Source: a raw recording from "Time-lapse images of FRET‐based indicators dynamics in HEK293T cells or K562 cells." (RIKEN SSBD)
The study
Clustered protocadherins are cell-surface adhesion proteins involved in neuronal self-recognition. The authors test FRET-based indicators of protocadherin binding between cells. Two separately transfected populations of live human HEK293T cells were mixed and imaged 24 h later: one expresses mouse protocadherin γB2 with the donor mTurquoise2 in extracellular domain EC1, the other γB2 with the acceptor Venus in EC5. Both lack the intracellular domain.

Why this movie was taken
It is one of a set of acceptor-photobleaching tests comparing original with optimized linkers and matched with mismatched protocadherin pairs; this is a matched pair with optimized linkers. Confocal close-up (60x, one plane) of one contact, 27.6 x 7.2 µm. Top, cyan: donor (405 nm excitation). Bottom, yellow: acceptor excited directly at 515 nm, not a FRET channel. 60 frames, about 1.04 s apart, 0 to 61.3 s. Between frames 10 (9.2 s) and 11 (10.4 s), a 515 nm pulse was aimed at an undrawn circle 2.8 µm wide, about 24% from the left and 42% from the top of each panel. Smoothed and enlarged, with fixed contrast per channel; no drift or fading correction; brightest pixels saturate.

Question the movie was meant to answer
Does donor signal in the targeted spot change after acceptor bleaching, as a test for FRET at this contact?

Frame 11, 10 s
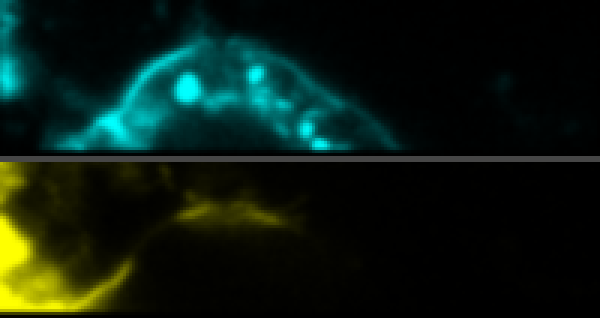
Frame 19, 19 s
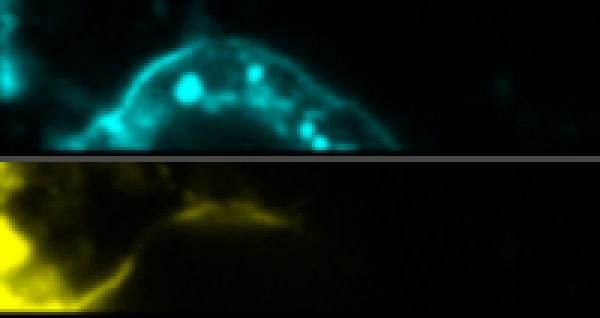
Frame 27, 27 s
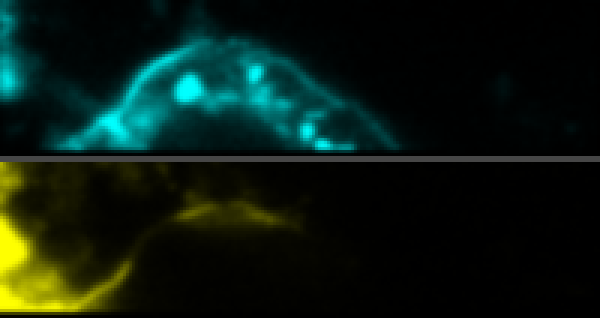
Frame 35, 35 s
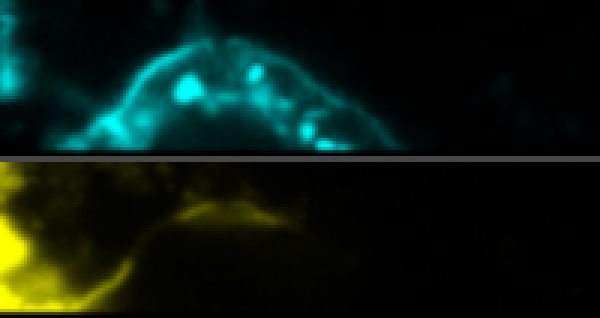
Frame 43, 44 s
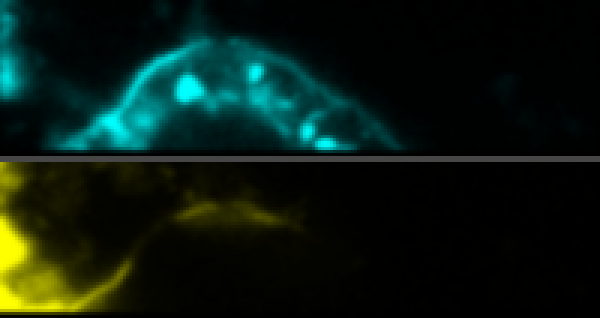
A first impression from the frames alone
Acceptor γB2 without an intracellular domain hardly exchanges along the contact for 51 s. Frames: the dim Venus thread in the gap rises only from about 11% to 13% of start within some 3 s and then gains nothing. The unbleached line below still ends at the same point, without visible softening, at 61 s. Knowledge: a freely diffusing single-pass protein should refill a gap this size within tens of seconds. Inference: most acceptor γB2 is held by trans partners and cis neighbours, because direct anchoring through its intracellular domain is not available. Crowding, a small reservoir of unbound γB2 or slow membrane flow at a tight contact could also contribute. The small early return occurs even at mid-gap, so it may be Venus photorecovery, and true exchange may be smaller still.

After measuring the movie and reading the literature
Tailless protocadherins stay put at cell contacts
When the fluorescent tags on a stretch of tailless protocadherin γB2 at a contact between two cells were bleached, very little unbleached protein moved in from the sides over the next 50 seconds, in this contact and in five others, but why it is held there was not tested.

The missing test comes first: no non-adhesive protein, binding-dead γB2 or free membrane was bleached in the movies opened. They can show whether γB2 moves along the contact, not why.

The protein lacks its intracellular domain, so restraint through that domain is gone. If it diffused like an ordinary single-pass protein, a 2.8 µm bleached stretch would largely refill within the minute recorded. It does not. Mid-gap Venus goes from 9% of its start to about 11% within 3 s, then only fades. Corrected for fading it is 13.6% at frames 14-18 and 13.0% at the end; diffusion at 0.03 µm²/s would have brought it to 45%.

The sharper test is the border between bleached and unbleached protein, whose width does not depend on uniform fading. In the main movie both borders stay put and sharp, giving D of 0.0003 ± 0.0002 and 0.0000 ± 0.0001 µm²/s, while simulated spreading of 0.001 is recovered. Three ways of extracting the line agree. A mobile minority near 10% is allowed, and the loss of 7-13% beyond the gap at the pulse may reflect it or stray light.

Gaps persist in six of six contacts. Eight of eleven borders give D of about 0.001 or less; one border in other2 and both in other6 widen, the latter in a contact that moves and fades. Corrected mid-gap signal rises slightly in three of six. The donor in the opposite cell keeps 98-102% of its extra brightness over the flanks in three of six movies and 57-69% in the other three. So both partners are well held in half the contacts, and less so in the rest.

The observation is confirmed; the cause is only partly supported. I favour trans pairs linked by cis contacts into a sheet. γB4 without its intracellular domain forms an ordered zigzag between HEK293 cells, which is the nearest known result and predicts this one. By contrast, LI-cadherin in HEK293 contacts diffuses at 0.124 µm²/s, and tailless E-cadherin loses its specific immobile fraction. Trans binding alone and general obstruction at a tight contact remain open. Imaging temperature is unknown. Light smoothing and single-plane imaging are the same in every frame and would not hide refilling.

The source paper (PMC8593154) used the bleach to measure FRET. It plots Venus in the bleached spot (Fig. 2d caption), so the flat trace is probably on the page, but I found no passage on mobility. I found no FRAP of a clustered protocadherin at a contact in the open literature; one relevant older paper was not accessible. What is new is a live, numerical limit on movement, not a surprise.

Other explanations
1. Trans binding alone with frequent rebinding (about 20%): not separated from trans plus cis here.
2. Crowding, a tight cleft or blocked membrane flow acting on any protein (about 12%): no non-adhesive control. Against: LI-cadherin diffuses in HEK293 contacts and about two thirds of a non-binding E-cadherin mutant recovers in junctions, both in other preparations.
3. Too few mobile neighbours (under 3% as sole cause): the neighbouring contact keeps 66% of its signal and its edge does not spread; free unbound γB2 may still be scarce.
4. Fading, smoothing or detector artefact hiding recovery (under 3%): the fit is independent of uniform fading, sees simulated D of 0.001, and the contact is not saturated. The 0.8-raw-pixel smoothing (0.11 µm) is the same in every frame and much narrower than the edges.
5. Fixed or cold cells (about 5%): donor organelles move in the frames shown and weak Venus haze beside the contact partly refills on one side (0.22 to 0.33). Imaging temperature is unknown; cold would slow but hardly stop a free protein.
6. A fast mobile minority (about 10% of Venus): not excluded. The early 2-3% rise and the 7-13% loss beyond the gap at the pulse would both fit it, as would reversible dark states and stray light. Reversible dark states are known for GFP-family proteins, not shown for Venus here.

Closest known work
Nearest: PMC11830823 (opened by keyword): γB4 lacking its intracellular domain forms an ordered, 'stably assembled' zigzag at HEK293 interfaces. Same type of construct and near-identical cell; differs in isoform and in being EM; no FRAP or mobility passage found. It predicts this result; what is left as new is a live measurement of how little the protein moves.
PMC3478510 (opened by keyword): FRAP of LI-cadherin at HEK293 contacts, D = 0.124 µm²/s with full recovery in minutes. Same kind of cell and assay, opposite outcome. It also cites mature E-cadherin plaques as about 90% immobile or D = 0.0007, attributed to the cytoskeleton.
PMC4728362 (opened by keyword): deleting the E-cadherin tail drops the immobile fraction from about 59% to about the 31% of a non-binding mutant. Same logic, opposite outcome for a tailless cadherin.
PMC8901172 (opened by keyword): proposed zipper-like cis/trans lattice for clustered protocadherins; no mobility passage found.
PMC8593154 (source, opened): same movies, no mobility analysis found.
PMC4660814 and PMC10544333 (opened by keyword) and PMC3847041: no FRAP passage found.
Fernàndez-Monreal 2009, in the source's reference list, was not found in the open collection, so an earlier protocadherin FRAP measurement there cannot be excluded.

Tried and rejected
A whole-profile diffusion fit gave a small non-zero D in all movies (0.0005-0.005; main 0.001); I preferred the edge fit because the early rise and uneven fading confound the whole profile. My first reading that three other movies show no measurable spreading was too strong: three of their edges are slightly above zero. My first reading that donor brightening persists only in main and other2 came from a fixed band without flank correction; with a ridge and flanks it also persists in other3 and decays in other4, other5, other6. Following sideways movement did not remove the widening in other2 or other6, so real slow spreading there is possible; movement along the contact was not corrected. Reading the early rise wholly as photorecovery was withdrawn for the main movie. The off-contact haze is only a weak positive control, since it refills on some sides and is partly out-of-focus light.

